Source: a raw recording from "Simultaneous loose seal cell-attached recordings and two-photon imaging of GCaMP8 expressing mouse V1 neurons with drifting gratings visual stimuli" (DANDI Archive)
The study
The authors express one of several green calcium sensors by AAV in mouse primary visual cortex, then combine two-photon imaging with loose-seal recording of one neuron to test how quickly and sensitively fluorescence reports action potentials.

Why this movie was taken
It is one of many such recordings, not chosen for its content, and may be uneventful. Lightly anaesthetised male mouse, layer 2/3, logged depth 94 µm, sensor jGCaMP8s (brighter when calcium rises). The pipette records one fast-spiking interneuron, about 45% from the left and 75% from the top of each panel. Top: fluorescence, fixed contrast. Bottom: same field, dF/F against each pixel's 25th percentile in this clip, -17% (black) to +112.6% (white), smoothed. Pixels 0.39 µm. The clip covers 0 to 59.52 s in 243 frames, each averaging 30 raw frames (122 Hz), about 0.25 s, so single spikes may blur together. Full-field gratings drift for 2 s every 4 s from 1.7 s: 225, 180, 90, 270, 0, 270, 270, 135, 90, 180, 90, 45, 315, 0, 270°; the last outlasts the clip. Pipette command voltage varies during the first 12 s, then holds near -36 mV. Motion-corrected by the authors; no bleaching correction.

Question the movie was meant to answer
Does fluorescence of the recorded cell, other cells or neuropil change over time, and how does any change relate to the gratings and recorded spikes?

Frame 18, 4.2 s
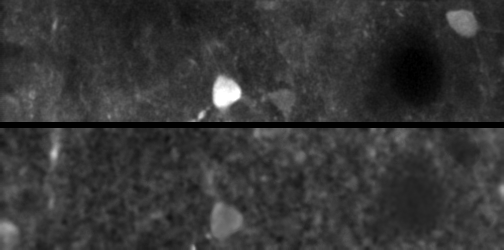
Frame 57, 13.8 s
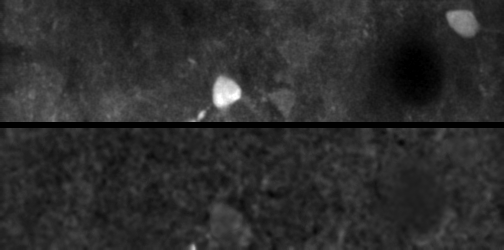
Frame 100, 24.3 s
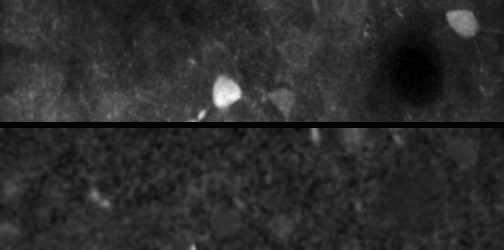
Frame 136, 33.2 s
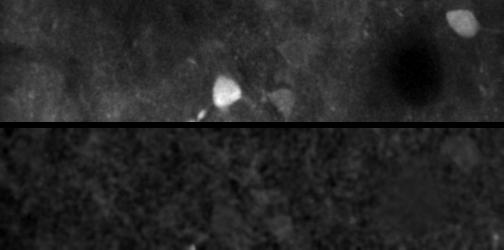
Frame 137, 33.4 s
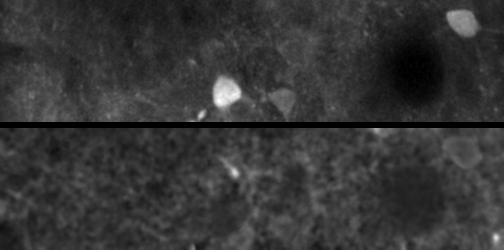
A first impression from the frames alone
A set of distant processes lights up in the blank gaps, often a little over a second after a grating ends. Frames: the same oblique line, at the same place and angle, is lit at 4.9, 17.0 and 28.8 s, and more faintly at 8.4, 13.5 and 33.4 s. All six times are between gratings, and I see it in none of the sampled grating frames. The three clearest events come about 1.1 to 1.3 s after offset. At 17.0 s the vessel-flank process and the corner patch are lit with it; at 28.8 s the vessel-flank process is; at 4.9 s the corner patch is. Inference: these may be axons or dendrites of one far-reaching cell, or a small ensemble, that grating drive suppresses and that rebounds in the blank. The notes treated these neurites as isolated spontaneous flashes. Only a subset of frames was reviewed, so chance and sampling remain possible.

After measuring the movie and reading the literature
Thin branch flashes mostly between stimuli, not only
In one recording a thin nerve-cell branch in mouse visual cortex flashed strongly six times, five of them in the grey pauses between moving stripes and one while stripes were on, a count that chance could give; a distant spot often lit up with it, for reasons unknown.

Three tests count against the finding as written. One of six strong events falls during a grating, the process shows no dip during gratings, and only one of the two proposed partners is coupled to it. Two needed tests could not be run: event rates over the whole session, and latencies at 122 Hz.

What is seen is a thin, branched process, about 60 µm long, left of the recorded interneuron. It lights up repeatedly at the same place, without image shift or focus change. Branching suggests a dendrite, which is inference. Averaging 30 raw frames and the fixed baseline could not draw such a line, but they limit timing to about 0.25 s and this clip holds only a third of the session.

With adjacent tissue subtracted, strong events come at 4.8, 8.5, 10.0, 13.2, 17.1 and about 29 s. Five of six are in gaps, which chance could give (p=0.11). The 10.0 s event begins just after a 90° grating starts. Six of 14 complete gaps contain an event and the last six contain none. Events do cluster from late gap to just after the next onset (p between 0.001 and 0.02), but the site was picked for that timing. Of 17 active sites examined without that choice, one is locked to the gap and one to the grating. The field as a whole has no gap preference. Gratings do not hide events.

The corner structure follows the line within half a second in 6 of 8 events, against 0-4 after whole-cycle shifts, and stays correlated without the two shared triple events (r=0.31). The flank does not (r=0.06). The line fires without either at 10.0 and 13.2 s and the flank fires alone at 36.8 s, so one cell spiking as a whole is unlikely. A shared network state does not explain the line-corner link: other sites were no more active at line events (p=0.74), although the 29 s event does fall at the neuropil maximum. That link is unexplained.

Spiking after grating offset is common here: three of five recorded pyramidal cells in other movies fire at least 79% of spikes in gaps, two do not. Three of five other movies have excess gap-only sites; two, and this movie, do not. This neurite may be another such case, but six events cannot show it.

The source paper, in passages read, treats cell bodies and does not describe this. The nearest paper opened, PMC4537103, reports delayed V1 responses after grating flashes. What is left is a single small example without a tested cause.

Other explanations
1. Delayed post-offset (off-type) firing of one or a few neurons, about 22%. For: peaks 0.8-1.7 s after offset; phase p=0.001-0.02; 3 of 5 recorded pyramidal cells in other movies fire at least 79% of spikes in gaps. Against: strong event in a grating at 10.0 s; 6 of 14 gaps; last 6 gaps silent. Tuning to the preceding direction was not testable: most directions occur once or twice.
2. Pure chance plus selection of the site: contained in the best explanation. For: binomial p=0.11-0.14; pooled field events 47.5% and 48.5% in gaps; only 1 of 17 sites independently gap-locked.
3. Small ensemble of line plus corner, about 12%. For: 6 of 8 coincidences, r=0.31 without shared triple events, partial r=0.41. Against: line alone at 10.0 and 13.2 s; the pair was picked by the first reader; 1.8% of distant pairs reach this r.
4. One far-reaching cell with global spikes at all three sites, about 4%. Against: the same dissociations and flank alone at 36.8 s. Branch-restricted events could rescue it; untested.
5. Motion, focus, averaging or baseline artefact, under 2%. Shifts, sharpness and raw top panel speak against. Fixed per-pixel percentile baseline and 30-frame averaging cannot create a line at one angle, but averaging limits timing to about 0.25 s, merges spikes, and could order the sites wrongly.
Suppression by gratings then rebound: no dip (p=0.42), no voltage; not supported.

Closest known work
Nearest opened: PMC4537103 (passages): grating flashes evoke an early and a long-delayed V1 response lasting about 2 s (patch clamp, somatic Fura-2 imaging, awake mice). Same: delayed activity in the grey period. Differs: brief flash rather than offset of a 2 s grating, cell bodies, awake. Left as new: only an example in one thin process with one distant partner, whose cause is untested.
PMC3403617 (opened, abstract-length): blank-period V1 firing after 1 s gratings carries the previous orientation, with slow global modulation. Differs: electrode array, no neurites.
PMC12369306 (opened, passages): post-inhibitory rebound in anaesthetised mouse V1 after optogenetic interneuron drive. Differs: light offset, not grating offset alone.
PMC5519560 (opened, passages): visually driven, spatially coherent neuropil in mouse V1 L2/3. Differs: bulk signal.
PMC6974354 (search result only, not opened): L5 soma, trunk and tuft signals strongly coupled in V1, fewer transients with distance. Differs: no offset timing.
PMC10060165 (source, opened, passages): says neuropil and fine-process signals are strong.

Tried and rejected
Motion or focus. Neuropil masking in gratings (98% vs 100% recovered). Field-wide gap preference (none). Grating-time dip of the line (none, p=0.42). Shared network state as cause of line-corner coupling (p=0.74; partial r unchanged). Single cell with global spikes (dissociations). Line-flank coupling (2 of 8, two events only). Tie to the pipette-recorded cell: caption counts of 8, 0, 4, 0 spikes in the seconds holding the 4.8, 8.5, 13.2 and 17.1 s events, so no consistent relation. Positive control: the same measurement finds the left-edge neuron's grating responses (R about 0.6, mean phase 1.4 s). Not run: 122 Hz latencies and whole-session rates (raw data not available here); direction tuning (too few repeats).

